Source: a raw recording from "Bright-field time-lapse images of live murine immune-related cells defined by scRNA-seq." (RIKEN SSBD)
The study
The depositors filmed single live mouse cells, then isolated each with an automated cell picker and profiled it by single-cell RNA sequencing, which gave its type. One set covers three cell lines (T cell, leukemia, hematopoietic progenitor), the other primary blood mononuclear cells (CD4+ T, CD8+ T and B cells).

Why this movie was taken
It is one of many recordings in a collection pairing label-free movies with sequencing-defined cell types, and was not chosen for any event. The cell was typed as the hematopoietic progenitor line; the three lines were imaged as a mixture (inferred from the file name). Greyscale bright field, Nikon Ti2-E inverted microscope, 20x objective, one focal plane. Brightness is optical contrast and depends on focus; there is no reporter. 30 frames, 1 min apart, 0 to 29 min. The field is a 32 x 32 µm crop, enlarged 4x to 0.08 µm per pixel, with one fixed contrast. The crop appears re-centred on the cell in each frame (inferred), so travel cannot be read. No treatment or control is recorded; medium, temperature and substrate are unknown.

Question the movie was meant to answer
What do the outline, size and internal texture of this cell look like over 29 min, and do they change?

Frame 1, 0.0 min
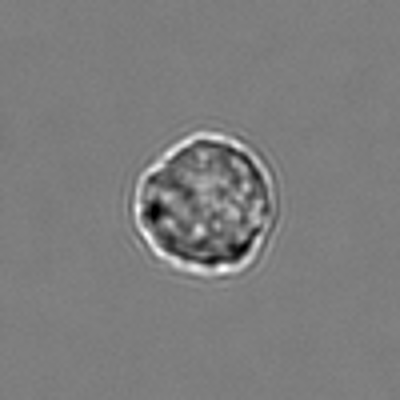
A hematopoietic progenitor is a non-adherent blood-forming cell. In such cells a large nucleus typically fills most of the volume, surrounded by a thin cytoplasm with mitochondria, vesicles and granules. Beneath the membrane, an actin-myosin cortex holds the cell round against its internal pressure. Local imbalances between cortical tension and that pressure let the edge flatten, bulge or ruffle within minutes, while motors and diffusion shuffle the organelles. This recording asks how stable the outline, size and texture of one sequencing-typed cell are over half an hour without stimulation.

The cell now looks intact and weakly attached, if at all: it is about 11 µm across, with a sharp, continuous boundary and no spread lamella or long protrusion. Its cortex is not uniformly round, since one flank is flattened with a shallow indentation beside a broad shoulder, probably reflecting uneven cortical tension. The interior is coarsely granular, as expected of organelles and chromatin with differing refractive index, but no nuclear border can be traced. A compact dense spot lies under the shoulder and a dense band follows the opposite lower margin; these could be granules, clustered organelles or membrane folds, and focus contributes to their darkness. Nothing indicates division, blebbing or death.

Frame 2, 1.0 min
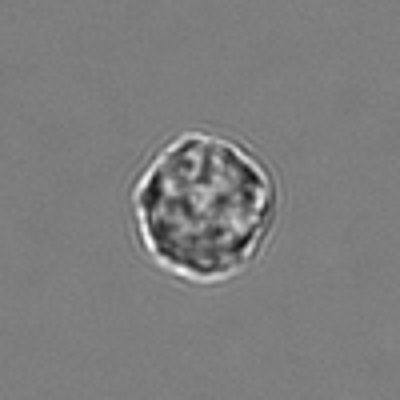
The cell is actively remodelling its surface: within one minute the shallow indentation beside the shoulder has smoothed into a nearly straight flank, and the shoulder has sharpened into a blunt corner. The opposite upper side has also flattened, so the outline is now polygonal. Overall size stays close to 11 µm, slightly longer on one axis, which argues for redistribution of cell volume rather than swelling or shrinkage. Local actin-myosin contraction and relaxation could produce this on such a timescale, though the cortex itself is not seen.

The interior is just as dynamic. The compact spot under the shoulder has given way to a longer dense patch beneath the new corner, and the lower marginal band has thinned and broken up, remaining strongest at one end. Such quick loss of form makes a single stable granule less likely than a membrane fold or organelle cluster. Rolling of this loosely held cell, or a focus shift, could also explain much of the new texture.

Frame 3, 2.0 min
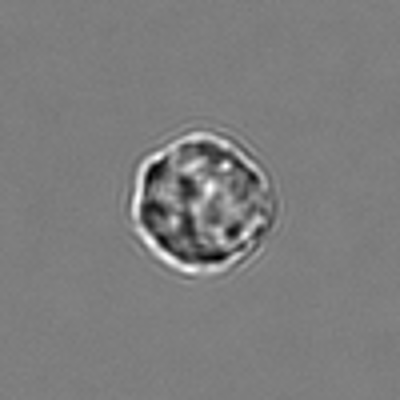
The cell keeps redistributing tension around its surface: the blunt corner seen a minute ago has opened into a flat facet bounded by two gentler corners, and the long axis has shortened slightly, leaving a more compact polygon about 11 µm across. With no clear loss of size, local cortical contraction and relaxation remain a likely cause, although a loose cell rolling would also present a new profile.

On the opposite flank, the margin has become less distinct and now looks doubled, with an oblique bright line inside a fainter outer contour. This side was already uneven at 1 min, so a small membrane fold, ruffle or shallow bulge is probably changing there; an edge tilting out of the focal plane could look similar.

Inside, the dense patches have rearranged again, with one beneath an upper corner and a heavier band along the lower margin. Few can be matched between frames, so whole-cell rotation or a focus change is at least as plausible as organelle transport.

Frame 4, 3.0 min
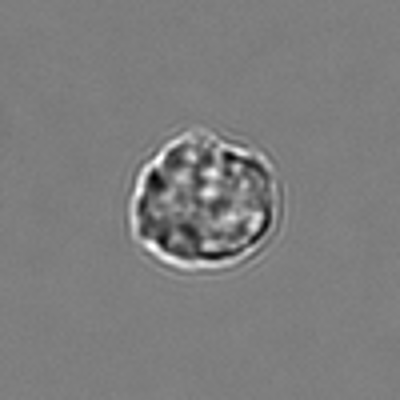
The cell is shifting its surface activity from one site to another: the doubled flank has become a single smooth, convex margin, while a small, low-contrast peak about 2-3 µm wide now projects from the top. A notch separates this peak from the rounded shoulder beside it. With cell size still near 11 µm, local redistribution fits better than swelling. The peak is probably a small ruffle or bleb, formed by actin-driven protrusion or by pressure pushing out a weakened patch of cortex; a single plane at 1-min spacing cannot tell these apart. The short life of the doubled margin suits a transient fold or bulge, though a focus change remains possible.

The dense patch inside the upper flank and the lower marginal band stay near their former positions, the band now extending further around the smoothed side. If these are the same structures, a large rotation is less likely than I suggested at 2 min. The finer central texture has still rearranged beyond tracking.

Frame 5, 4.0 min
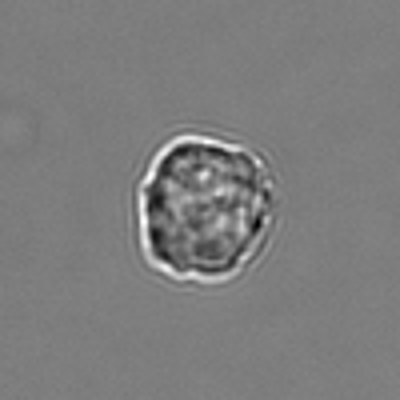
The cell takes back its upper peak and becomes active on another flank. The top is now smoothly convex, while the right margin has become ragged and beaded over a few micrometres. The longer axis has swung from roughly horizontal to vertical, and small notches interrupt the upper left flank and lower edge. A clockwise roll could have carried the peak round to the right, but it is not needed to explain the weak margin there: this side has had about the faintest rim since 0 min. The granules also match a quarter turn no better than no turn. Since they match poorly at any angle, tumbling is not excluded.

Local cortical remodelling is therefore the simpler reading: a peak can retract within a minute while another patch ruffles or bulges. The beading could be a small fold or ruffle, or an edge tilted out of focus. The projected size is essentially conserved, which argues against swelling. Interior dense patches cannot be matched securely, although the center now appears finer and more even.

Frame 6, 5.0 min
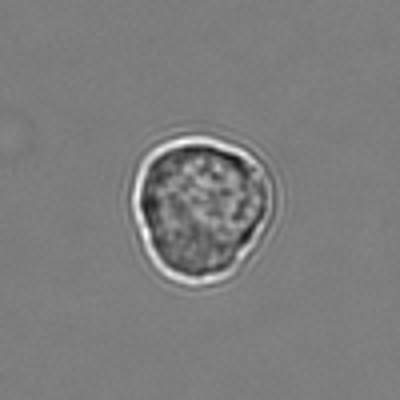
The cell smooths its surface without yet rounding up, so this minute looks more like local relaxation than another large change of orientation. The small notches on the upper left and lower edges have gone, as expected if local contractions eased or folds flattened under internal pressure. The body still tapers downward, about 11 by 12 µm, because the lower flanks on both sides stay flattened or slightly drawn in. The ragged right margin has become a continuous, low-contrast convex cap about 3-4 µm wide, partly set off from the cell body by a dark inner arc. Its smooth contour now favours a shallow bleb or thin bulge over a ruffle, though an edge settling back into focus could look similar.

The weak margin, the dense patch below it and one on the opposite side all stay near their earlier positions, which argues against much rotation this time. The rest of the interior has become finer-grained, through organelle rearrangement or a focus shift. The projected area hardly changes, with no sign of swelling.

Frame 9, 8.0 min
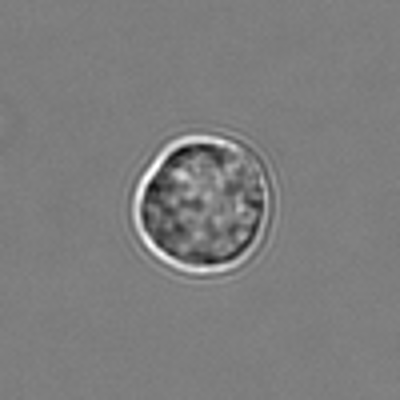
The cell rounds up completely and then breaks symmetry again. By 6 min the bulge on the right flank and the flattened sides are gone, leaving a smooth, nearly circular profile about 10.5-11 µm across that persists at 7 min. The granules keep their arrangement between those two minutes, so the cell is briefly quiet as well as round.

A more uniform cortical tension would produce this shape, probably as the bulge was pulled back in. Rolling that turned the bulge toward or away from the objective could also hide it. Mitotic rounding is unlikely, since the circular shape lasts only minutes and no condensed chromosomes are visible.

By 8 min the upper left flank has flattened and a low-contrast convex cap has appeared on the upper right, near the site of the earlier bulge. A thin bleb is plausible. However, the right margin was already the dimmest part of the rim while the cell was smooth and circular, at about a third of the contrast on the left. Part of the faintness on this side is therefore probably optical and not a sign of weak cortex. The interior looks coarser, but focus or rotation could explain that. There is no clear swelling.

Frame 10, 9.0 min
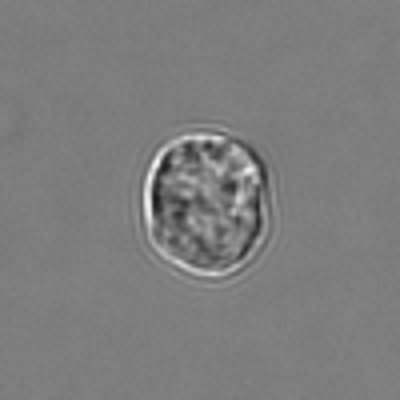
The cell loses its near-circular profile and becomes a slightly elongated, faceted body, about 10 by 11.4 µm compared with roughly 11 µm both ways a minute ago. The upper left flank has become convex again while the lower left and lower right flanks flatten. One side narrows as the other axis lengthens, which fits uneven cortical contraction redistributing the contents; the slightly smaller projected area is within what focus or tilt could produce.

The low-contrast cap on the upper right persists, now ending at a small step above a straightened right flank. The step makes a real shallow bleb or thin bulge plausible. Its fixed position is weaker evidence, because the rim on this side has stayed faint through every shape so far, the circular one included, as a standing optical bias would make it. The flattened regions do shift around the outline while granules fail to show a matching turn, so reshaping is likely, with tilt a contributor.

A dense spot just inside the cap may be the same one as before, but most other texture has rearranged. The thinner bright rim suggests a focus shift contributes.

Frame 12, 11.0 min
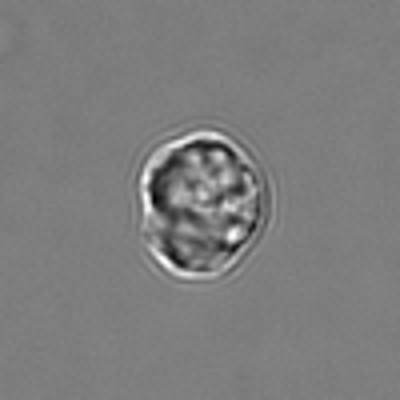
The cell now remodels its surface at several sites at once. By 10 min it is slightly rounder, but a pale, granule-poor crescent about 1 µm wide has opened beneath the upper left margin, and the left flank has developed a faint edge ending in a step. At 11 min the crescent persists under a shoulder, while an indentation sits above a faint, uneven patch on the lower left. Clear fluid between membrane and granular contents suits a shallow bleb; a thin actin-rich fold that excludes organelles would look similar.

The right margin remains faint, but the new features on the left lie on the side where the rim is otherwise brightest, so they are the better evidence of local cortical change. With the cell still about 10 by 11.5 µm, uneven contraction fits better than swelling. From 10 to 11 min the interior matches best with almost no turn, though only weakly, which favours reshaping over rolling.

A bright spot near the lower right margin may persist from 10 to 11 min, possibly a vesicle or droplet, but the brightest spot at 10 min, near the top, is lost. The dense submarginal bands have strengthened, which may partly reflect focus.

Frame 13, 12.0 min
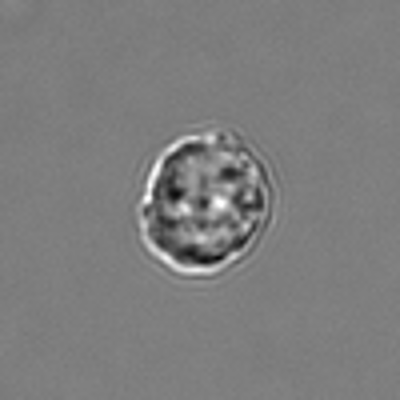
The cell loses its pale upper-left crescent and becomes more compact, while activity moves to the top. Granular contents now reach close to a smooth, convex margin there, as expected if a shallow bleb was pulled back or filled with cytoplasm. In other cells blebs typically retract within a minute or two, which fits a crescent seen only at 10 and 11 min, though a flattening fold would look the same.

A small, ragged, low-contrast bump about 2 µm wide now interrupts the upper right edge, probably a new ruffle or bleb. The left-flank indentation has shrunk to a tight notch with a dense dot, and the right flank bulges slightly further. The cell is wider and shorter, about 10.5 by 11.3 µm, which favours redistribution over swelling. Because the left and right irregularities roughly keep their places, a large in-plane roll is unlikely, but tumbling is not excluded.

The bright spot has left the lower right margin. One nearer the center could be the same vesicle, but the rest of the texture has changed too much to match it.

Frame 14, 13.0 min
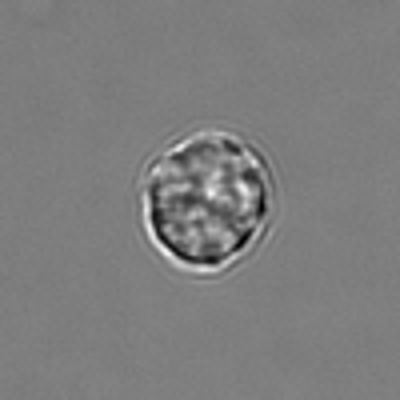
The cell smooths two of its surface irregularities while the upper left flank becomes active, so the cortex is still remodelling rather than settling. The ragged bump at the top has become a smooth, convex margin with a dense patch just beneath it, and the left notch with its dot has gone. A ruffle or bleb being pulled back and a fold flattening would explain these changes. Meanwhile the upper left flank has flattened beside a faint, low-contrast shoulder, and the right flank has gained a blunt corner.

A partial clockwise roll could carry the left notch to the new shoulder and the bump toward the weak upper right edge. The interior gives it little support, since the granules match a clockwise turn worse than no turn at all, although neither match is strong. The dense submarginal band is thinner and more continuous along the lower margin, which could reflect focus as much as organelle redistribution. The cell is about 10 by 11.2 µm, with no swelling. A bright spot near the center may be the same vesicle as before.

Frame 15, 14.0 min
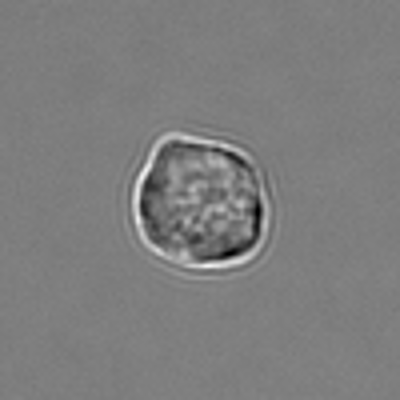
The cell pushes out a broad, blunt corner on its upper left flank, where the faint shoulder appeared a minute ago. The margin below it is shallowly concave and the top has straightened, so tension now differs strongly between neighbouring stretches of surface. The corner has no constricted neck, and its contents look no clearer than the neighbouring cytoplasm. This suits a low, broad protrusion, driven by actin or by pressure against a softened cortex, better than a fresh, clear, round bleb. It could also be an existing bulge rolled into profile, although its match to the earlier shoulder favours local growth.

The cell is now about 11 µm both ways. It has widened by roughly half a micrometre, which tilt or focus could account for, so swelling is not established. The rim is sharper almost all round, including most of the formerly weak right margin, and the interior is finer and lower in contrast. A focal shift probably explains much of this. The dense band has faded at lower left but remains at lower right, and the bright central spot can no longer be identified.

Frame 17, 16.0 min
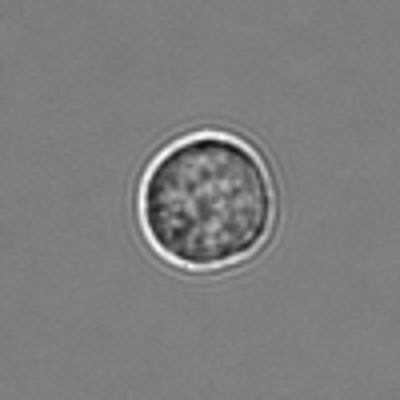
The cell takes back its blunt corner and rounds up for a second time, after the circular phase at 6-7 min. Most of the corner is gone within a minute: by 15 min the concave left flank is convex, leaving only a low shoulder at the top beside a shallow dip on the upper right. By 16 min those have smoothed too, and only a slight flattening remains at lower right. Retraction of the corner followed by evening-out of cortical tension would produce this order. The return to a near-circle suggests this is the shape the cell falls back to between local deformations.

The shoulder could be the corner carried slightly clockwise, but the dense right margin does not move with it from 14 to 15 min. Dense patches at lower left persist from 15 to 16 min, which also argues against a large in-plane roll; tumbling remains possible. Size stays near 11 µm, so the widening at 14 min was not the start of swelling. The thicker bright rim may reflect a rounder edge or a focus shift.

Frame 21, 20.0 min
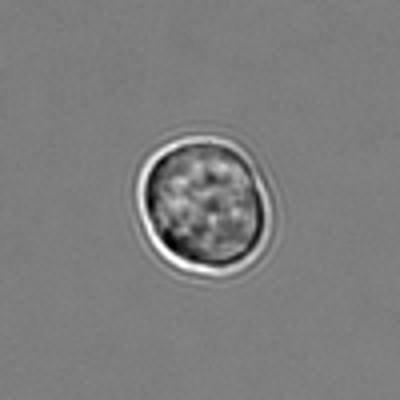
The cell passes through a quiet interval and then elongates gradually. At 17 min it is still nearly circular, with a straight lower right facet. By 18 min its left side forms a low, blunt corner between flatter stretches, and by 19 min that corner has rounded, the cell has narrowed a little and a small step marks its upper right flank. These are minor changes: the outline shifts less per minute than at most earlier times, the rim is smooth and no cap or notch appears. Cortical tension seems nearly even, with a slow bias building.

At 20 min the step has become a shallow indentation opposite a flattened lower left flank, leaving the cell about 10 by 11.7 µm along a diagonal. Contraction along these opposing flanks, pushing contents toward both ends, is a likely cause; the profile gives no sign of swelling.

The granules keep nearly the same orientation through 18 min. A dense patch at lower left darkens and stays there from 18 to 20 min, perhaps clustered organelles or a membrane fold. These and the persistent upper right step argue against a large in-plane roll, though tilt or focus could affect contrast and apparent elongation. The indentation is too shallow to suggest a division furrow.

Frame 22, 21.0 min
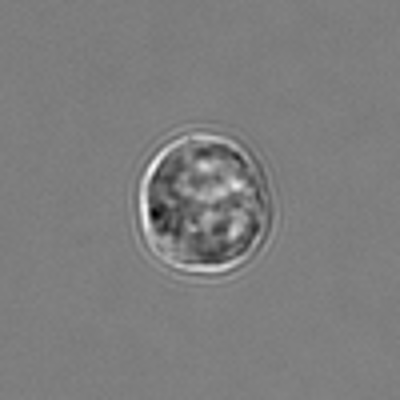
The cell releases much of its diagonal elongation, but the surface does not become uniform. The flattened lower left flank now bulges outward, leaving a profile of about 10.3 by 11.1 µm. A pale, granule-poor wedge fills this flank where the dense patch lay a minute ago. This suits a shallow bleb, with fluid pushing the membrane ahead of the granules as local contraction eases, though a thin actin-rich bulge would look the same. The upper right indentation has also given way to a convex but faint, ragged margin, like the weak edge seen on this side earlier.

A compact dense spot now sits higher on the left flank, about 2.5 µm from the former patch. If it is the same structure, it was displaced or carried clockwise; a small nick in the top margin, if also the same, shifts the opposite way, so a simple in-plane roll fits poorly. Tumbling remains possible, and the thinner rim suggests that focus contributes to the coarser interior. There is no sign of swelling.

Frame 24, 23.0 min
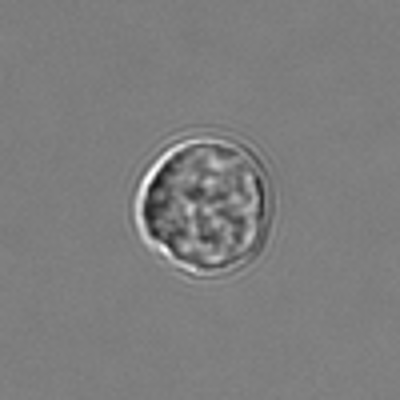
The cell fills its lower-left bulge and then loses it. By 22 min granular contents occupy the formerly pale wedge, which now forms a blunt corner set off by a step on the left flank. The cell is stretched to about 12 µm along that diagonal. Over this minute the rest of the granules match best with no turn at all, so the corner grew by local reshaping and was not simply rolled into view. Granules entering the wedge favour a pressure-driven bleb or broad bulge over the organelle-excluding fold I allowed at 21 min.

By 23 min the corner is gone, leaving a tight notch and flattened flank below a smooth left side. Local actin-myosin contraction could have pulled the bulge in. A counterclockwise roll of roughly 40° would carry both the left step to the notch and the lower-right dense band to the right side. The finer interior does not follow such a turn, but it matches no other angle either, so roll or tilt remains possible.

The cell is now about 10 by 10.7 µm, so the elongation was transient. A faint crescent outside the dense right arc could be a new shallow bleb, or an edge tilted out of focus.

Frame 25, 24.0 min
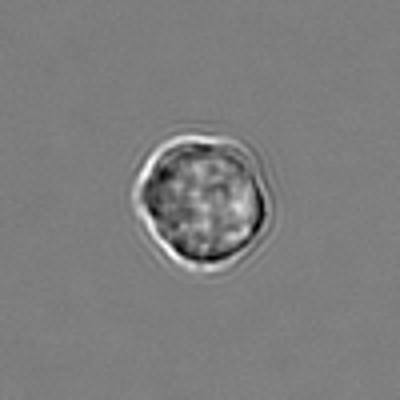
The cell straightens its lower left flank and takes back the faint right-hand crescent, while the upper right becomes a distinct bulge. The tight notch has opened into a long, nearly flat facet ending at a blunt corner on the left, as if a local fold or contraction had spread along more of the cortex. Where the crescent lay, granular contents and a dense band now run close to a sharp margin from the right side to the bottom. A shallow bleb refilling would look like this, but the stronger band suggests focus contributes.

The upper right, already faintly doubled at 23 min, now forms a low cap over an inner dark arc, beside a shallow dip in the top. The doubled edge and the dip suit a real shallow bulge; its being on the habitually faint side adds little, since that side is faint even when the cell is round. A modest clockwise roll could carry the notch toward the left corner, but not explain the cap staying put. At about 10.5 by 10.8 µm, the cell shows no swelling.

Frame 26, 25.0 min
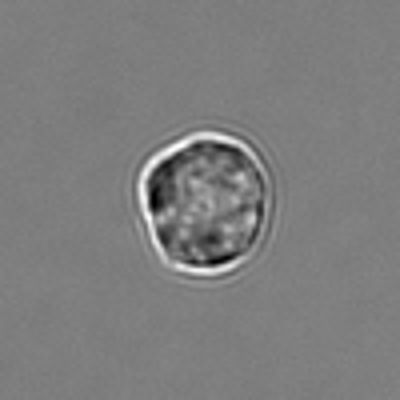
The cell takes back its upper-right cap and draws in the upper left flank, so its surface activity shifts again rather than settling. Where the cap stood outside a dark inner arc, a smooth convex margin now has granular contents close beneath it, as expected if a shallow bleb was retracted or refilled. The upper left, convex a minute ago, is now almost straight with a slight dip, probably from local cortical contraction.

The long lower-left facet has become steeper and the left corner sits higher, which a clockwise roll of about 20° could explain. The dip in the top does not fit, since the nearest one now lies counterclockwise of it, and the granules show no clear match to such a turn. Reshaping is therefore needed, and any roll is unproven. The dense band has weakened on the right but stays strong below, while a broad dense patch fills the upper left corner; organelle displacement, tilt or focus could all contribute. At about 10.2 by 11.3 µm, the cell is narrower and taller, favouring redistribution over swelling.

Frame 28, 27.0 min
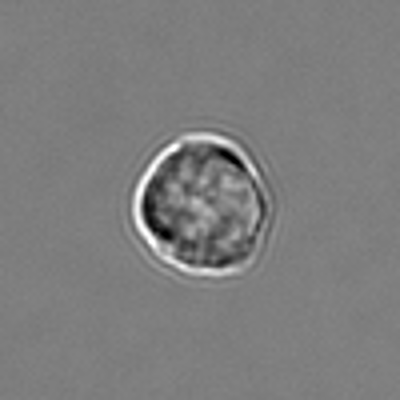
The cell rounds out its drawn-in upper left flank and shifts its bulging to the right side, then becomes angular again. By 26 min the upper left is convex, while a low-contrast cap covers the right side and ends at a distinct step at lower right. The granules keep their orientation to within about 10° over this minute, so these are changes of shape and not a roll. The step makes another shallow bleb or thin bulge plausible, though this side of the rim is always faint. By 27 min the cap has narrowed to a blunt corner above a faint, slightly concave flank, probably as the bulge was partly pulled back, and a small step marks the upper left.

The dense left patch and the lower left indentation both shift roughly 20° counterclockwise from 26 to 27 min, the indentation becoming a pale, granule-poor wedge. A modest roll could carry them together, but the upper left step barely shifts and the right corner does not follow, so reshaping or tilt must contribute. The lower dense band fades as the upper right one darkens, which may be organelle displacement or focus. At about 10.5 by 11.3 µm, the cell shows no clear swelling.

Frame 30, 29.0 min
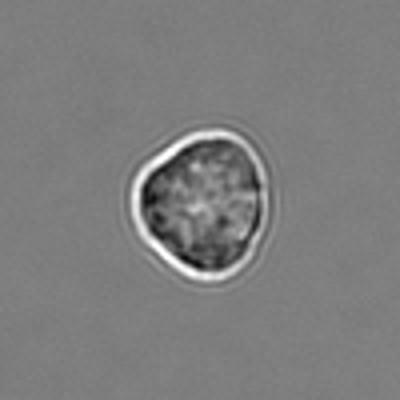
The cell ends the recording by drawing in two flanks around a broad, blunt left corner. By 28 min the upper left step has become a shallow dip, the pale lower-left wedge is gone and the lower right is straight. By 29 min both left flanks are long, nearly flat facets, while the right corner has rounded into a convex margin above a slight dip. Contraction along the flattened cortex, displacing contents toward the ends, probably shapes this rounded triangle.

A simple in-plane roll fits poorly: the dense left patch shifts clockwise by 28 min, while the nearest surface dip lies counterclockwise of the former step, and from 28 to 29 min the granules keep their orientation as the flanks flatten. The thicker rim points to a focus shift, which may explain the fading upper-right band and part of the apparent lengthening to about 10.7 by 12 µm.

Over 29 min the outline and texture changed repeatedly, with two near-round intervals (6-7 and 15-19 min) but no sustained swelling, lasting polarity, division or visible sign of death. The movie supports a restless surface, with real reshaping where the granules held their orientation; elsewhere tumbling cannot be separated from it.

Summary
A hematopoietic progenitor is a non-adherent cell whose actin-myosin cortex normally balances internal pressure. Where tension rises, the surface flattens; where the cortex weakens or actin pushes, it bulges. This cell, about 10 to 12 µm across, alternated between irregular and near-round states. It was angular at 0-2 min, formed a small peak at 3 min, had a ragged right flank at 4 min and tapered below a low-contrast cap at 5 min. It was nearly circular at 6-7 min, then reshaped at several sites from 8 to 13 min, with a pale crescent at 10-11 min. A blunt corner at 14 min was gone by 16 min. From 15 to 19 min the cell was near-round and comparatively quiet, then elongated by 20 min, bulged at lower left at 21-22 min and drew in by 23 min. Later caps and facets ended in a rounded triangle at 29 min. Cortical remodelling is the probable cause. It is best supported at 21-22, 25-26 and 28-29 min, when the outline changed while the granules kept their orientation. Elsewhere tumbling and focus changes contribute to an unknown extent.

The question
The movie answers partly. The outline clearly changes: the cell is angular at 0 min, capped at 5 min, nearly circular at 6-7 and 15-19 min, and a rounded triangle at 29 min. Projected size shows no trend over 29 min; the larger profile at 29 min has a thicker rim, so focus may enlarge it, and volume was not measured. The interior stays granular with no traceable nucleus. It is coarsest at 2-3 and 11-12 min and finest at 5-7, 14-15 and 26 min. Those texture changes cannot be assigned securely to organelle movement, because focus and orientation vary too. No division or death is visible. Another progenitor in the collection (plate11_31) is also angular with ragged, faint margins, so the behaviour is not unique to this cell, but two cells do not define the type.

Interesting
1. Shape and texture change together: the interior is fine and the rim thick when the cell is near-round at 6-7 and 15-17 min, and coarse with a thin rim at 11-13 min. Even cortical tension may round the cell and change which level is in focus, or focus drift may alter both appearances. Confidence is moderate for the association, low for the cause. Z-stacks with F-actin and myosin markers would separate them.

2. A pale, granule-poor wedge at 21 min fills with granules by 22 min, without a detectable turn of the interior, and is lost by 23 min. This order suits a pressure-driven bleb that fills and retracts; in other cells blebs expand in about 10-30 s and retract over 1-2 min [PMC4632591]. Confidence is moderate for the sequence, low for the mechanism. Membrane and actin markers at 1-2 s intervals, with or without blebbistatin, would separate bleb from ruffle.

3. The right margin is the faintest part of the rim in nearly every frame, even when the cell is circular, and a dense patch often lies on the left (0, 5, 21, 25-29 min). A standing optical bias would explain the fixed faint side without a weak cortex, although the steps and doubled edges of some caps there look real. A weakly anchored cell with a persistent orientation is the alternative; in plate11_31 the faint side moves around the cell. Confidence is low. Rotating the dish would tell optics from biology, and tracking nucleus and centrosome in 3D would test polarity.

